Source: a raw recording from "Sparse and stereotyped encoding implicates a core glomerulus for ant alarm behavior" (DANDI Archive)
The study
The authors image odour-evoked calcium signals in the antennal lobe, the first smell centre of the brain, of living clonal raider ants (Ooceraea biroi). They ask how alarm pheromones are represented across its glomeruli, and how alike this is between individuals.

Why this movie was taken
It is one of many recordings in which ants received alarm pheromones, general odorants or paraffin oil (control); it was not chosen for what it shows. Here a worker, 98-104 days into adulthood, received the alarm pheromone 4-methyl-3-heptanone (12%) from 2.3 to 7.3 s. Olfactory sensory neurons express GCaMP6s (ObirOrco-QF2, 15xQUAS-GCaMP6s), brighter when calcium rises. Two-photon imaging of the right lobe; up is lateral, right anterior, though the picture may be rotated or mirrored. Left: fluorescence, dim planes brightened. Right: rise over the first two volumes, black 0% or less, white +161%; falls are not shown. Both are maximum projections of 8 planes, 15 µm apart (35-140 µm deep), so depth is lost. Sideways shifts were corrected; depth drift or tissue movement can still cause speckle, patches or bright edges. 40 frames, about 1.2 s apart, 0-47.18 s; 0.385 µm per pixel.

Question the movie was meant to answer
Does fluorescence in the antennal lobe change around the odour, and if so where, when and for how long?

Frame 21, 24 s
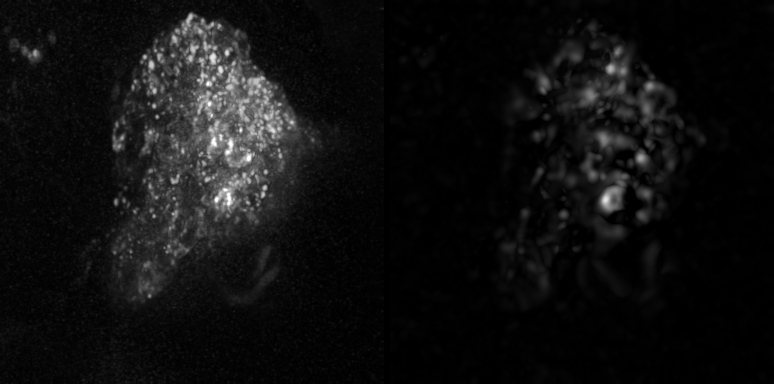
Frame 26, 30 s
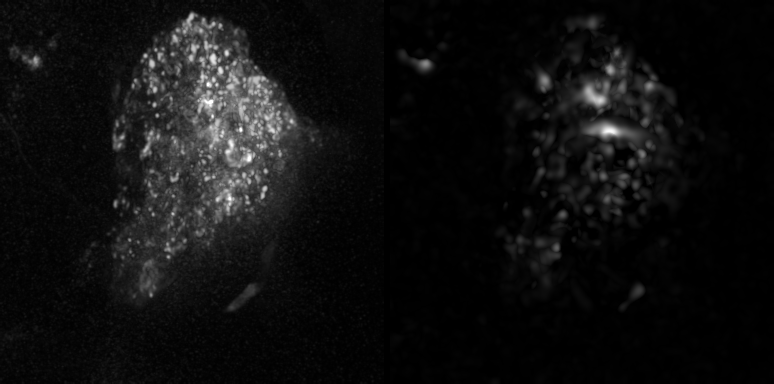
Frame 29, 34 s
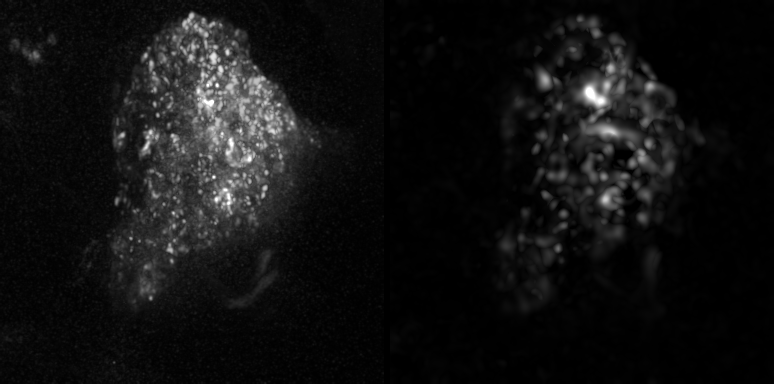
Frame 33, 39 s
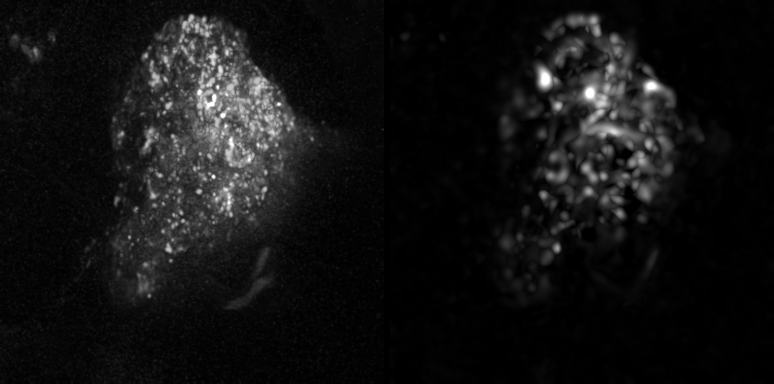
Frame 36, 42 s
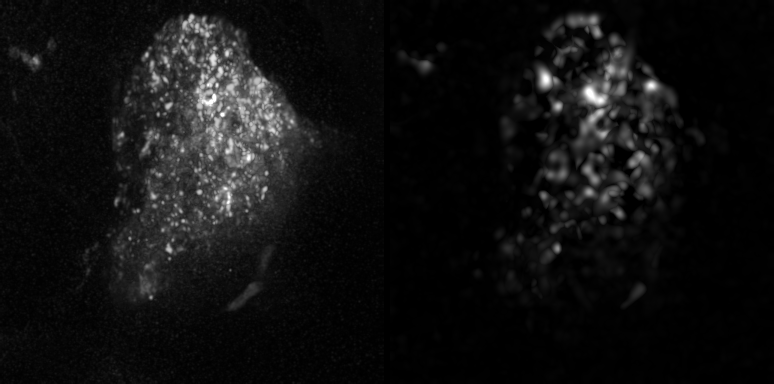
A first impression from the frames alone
A late, growing rise survives the lobe's return toward its starting position. A faint patch at 24-25 s strengthens from 29 s, becomes one of the brightest sites by 38-45 s, and remains as a hook with a halo at 47 s when most other rises vanish. It is much weaker at 19-22 s, although the posterior-flank flare suggests a similar tissue position then. Position alone therefore explains it poorly. Possibilities include spontaneous bursting in one receptor type, a very slow or off-type response, modulation of terminals by an alarm state, or calcium overload in damaged or heavily illuminated terminals. Its shape does change with depth, so motion still contributes.

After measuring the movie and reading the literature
A late glow in an ant's smell centre
In one ant, a small spot in the smell centre lit up about 20 seconds after a puff of alarm scent ended, more than the measured tissue movement explains, and a smaller late rise appeared at about the same place in the one other recording of that ant with that scent; the cause is unknown.

What could not be tested comes first. No odour-free or paraffin movie was offered, only 8 of 33 planes are projected, nothing was registered in depth, and trial order is unknown. The cause of the event is therefore open.

Ant olfactory sensory axons end in glomeruli. In this recording, sites that brighten with the odour peak near 8 s. A lateral patch lights much later. Is it neural, or tissue drifting through focus? Drift is large: texture similarity to frame 1 falls to 0.19 by frame 34 and returns to 0.62 at frame 40, and it drives much of the dF/F panel.

The patch nevertheless rises in raw fluorescence while the lobe mean falls. Against earlier frames of the most similar pose, it holds the lobe's largest rise in 14 of 16 frames from frame 25 on, including the last, but in only 2 of 24 earlier frames. Those two, and high scores elsewhere in early frames, show that pose can mimic it weakly. A blind rule applied to all of the lobe finds only this hook in this movie. Three puncta light at about 28, 33 and 38 s. The first reader's central claim stands, with true onset near 28 s; a fourth candidate punctum does not rise.

In the ant's other 4-methyl-3-heptanone movie, a late rise appears at 41 s within a few pixels of the aligned site. Only 0.9% of template placements do as well over all onsets; the 6-methyl-5-hepten-2-one movie gives nothing. This repeat is weaker than the main event. It follows a one-frame jerk, involves two of three puncta, comes with a small pose step, and fails the blind rule. In 1 of 3 other ants a clear late event occurs elsewhere in the lobe near 33 s in steadier tissue, roughly doubling raw signal and then decaying.

The projection could contribute: a maximum over sparse planes can let a punctum from a neighbouring depth enter, and dF/F over two baseline volumes exaggerates drift. Raw matched-pose rises make that unlikely as the whole story for the main event, less so for the repeat.

Different latencies favour spontaneous or state-dependent bursting over a fixed off response; a delayed odour effect rests on three trials and cannot be excluded. The source paper could not be opened. The nearest opened work is spontaneous OSN activity in developing ants; Drosophila ORN axons show off and prolonged responses. What remains possibly new is an adult, focal, late event in one ant.

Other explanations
1. Delayed response to, or re-exposure to, lingering 4-methyl-3-heptanone: about 20% of causes. For: late rise in 2 of 2 trials with this odour, 0 of 1 with 0.75% 6-methyl-5-hepten-2-one. Against: latency differs by about 13 s; sites that peaked at 8-9 s do not re-peak with it. Three trials cannot decide.
2. Depth drift, or a neighbouring plane's punctum, alone: about 20% for the main event, higher (about 35%) for the repeat. For: large drift, 8 of 33 planes, no z registration, pose-related brightening here at f10 and f16, jerk before the repeat. Against: checks.
3. Photodamage or calcium overload: about 10% of causes. For: late and sustained. Against: local; the event in rec_15998139 decays 183 to 130. Trial order unknown.
4. Alarm-state modulation of terminals: about 10% of causes; untested. Lobe mean does not rise, so it would have to be glomerulus-specific.
The remaining 15% of causes is unassigned.

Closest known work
Nearest: PMC13733831 (opened; abstract only available), spontaneous OSN activity in developing ants, with long calcium events by mid-metamorphosis and synchronous events before eclosion. Same: ant OSNs active without odour. Differs, and left as possibly new: a focal late rise in axon terminals of a 98-104-day adult, tens of seconds after alarm odour; spontaneity is not shown here.
PMC5960692 (opened, passages): Drosophila ORN axons show on, off and prolonged glomerular responses. Differs: post-odour pattern evolves at offset, not first about 20-34 s later.
PMC11265976 (opened, passages): same species and method; 3-hexanone response in PG_b declines more slowly in old ants. Differs: slow decay, not late onset.
PMC6581506 (not opened, abstract): sustained ORN-terminal calcium in Drosophila. Differs: odour-driven.
PMC12062127 (not opened, abstract): spontaneous transients in cultured Drosophila projection neurons. Differs: cell type.

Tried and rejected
Earlier claim that texture in rec_15994014 was unchanged across the event: withdrawn, because the 'before' window included the jerk at f33; excluding it, 0.86 across against 0.90-0.92 within. dF/F at the site before about 28 s as part of the event. Arc at (130,219): no raw rise. Posterior-flank (78,155) and anterior-edge (86,262) spots as equals: raw ratio 1.26 and 1.16 late, 1.01 and 0.99 at f40. Late flickers in rec_16001868: none pass the blind rule. In rec_15993882 two small sites pass it, (122,212) and (140,207), with late levels 1.11 and 1.24 times the early maximum, but they do not coincide with the aligned template. Equating the rec_15998139 site with this one: more medial, depth unknown.

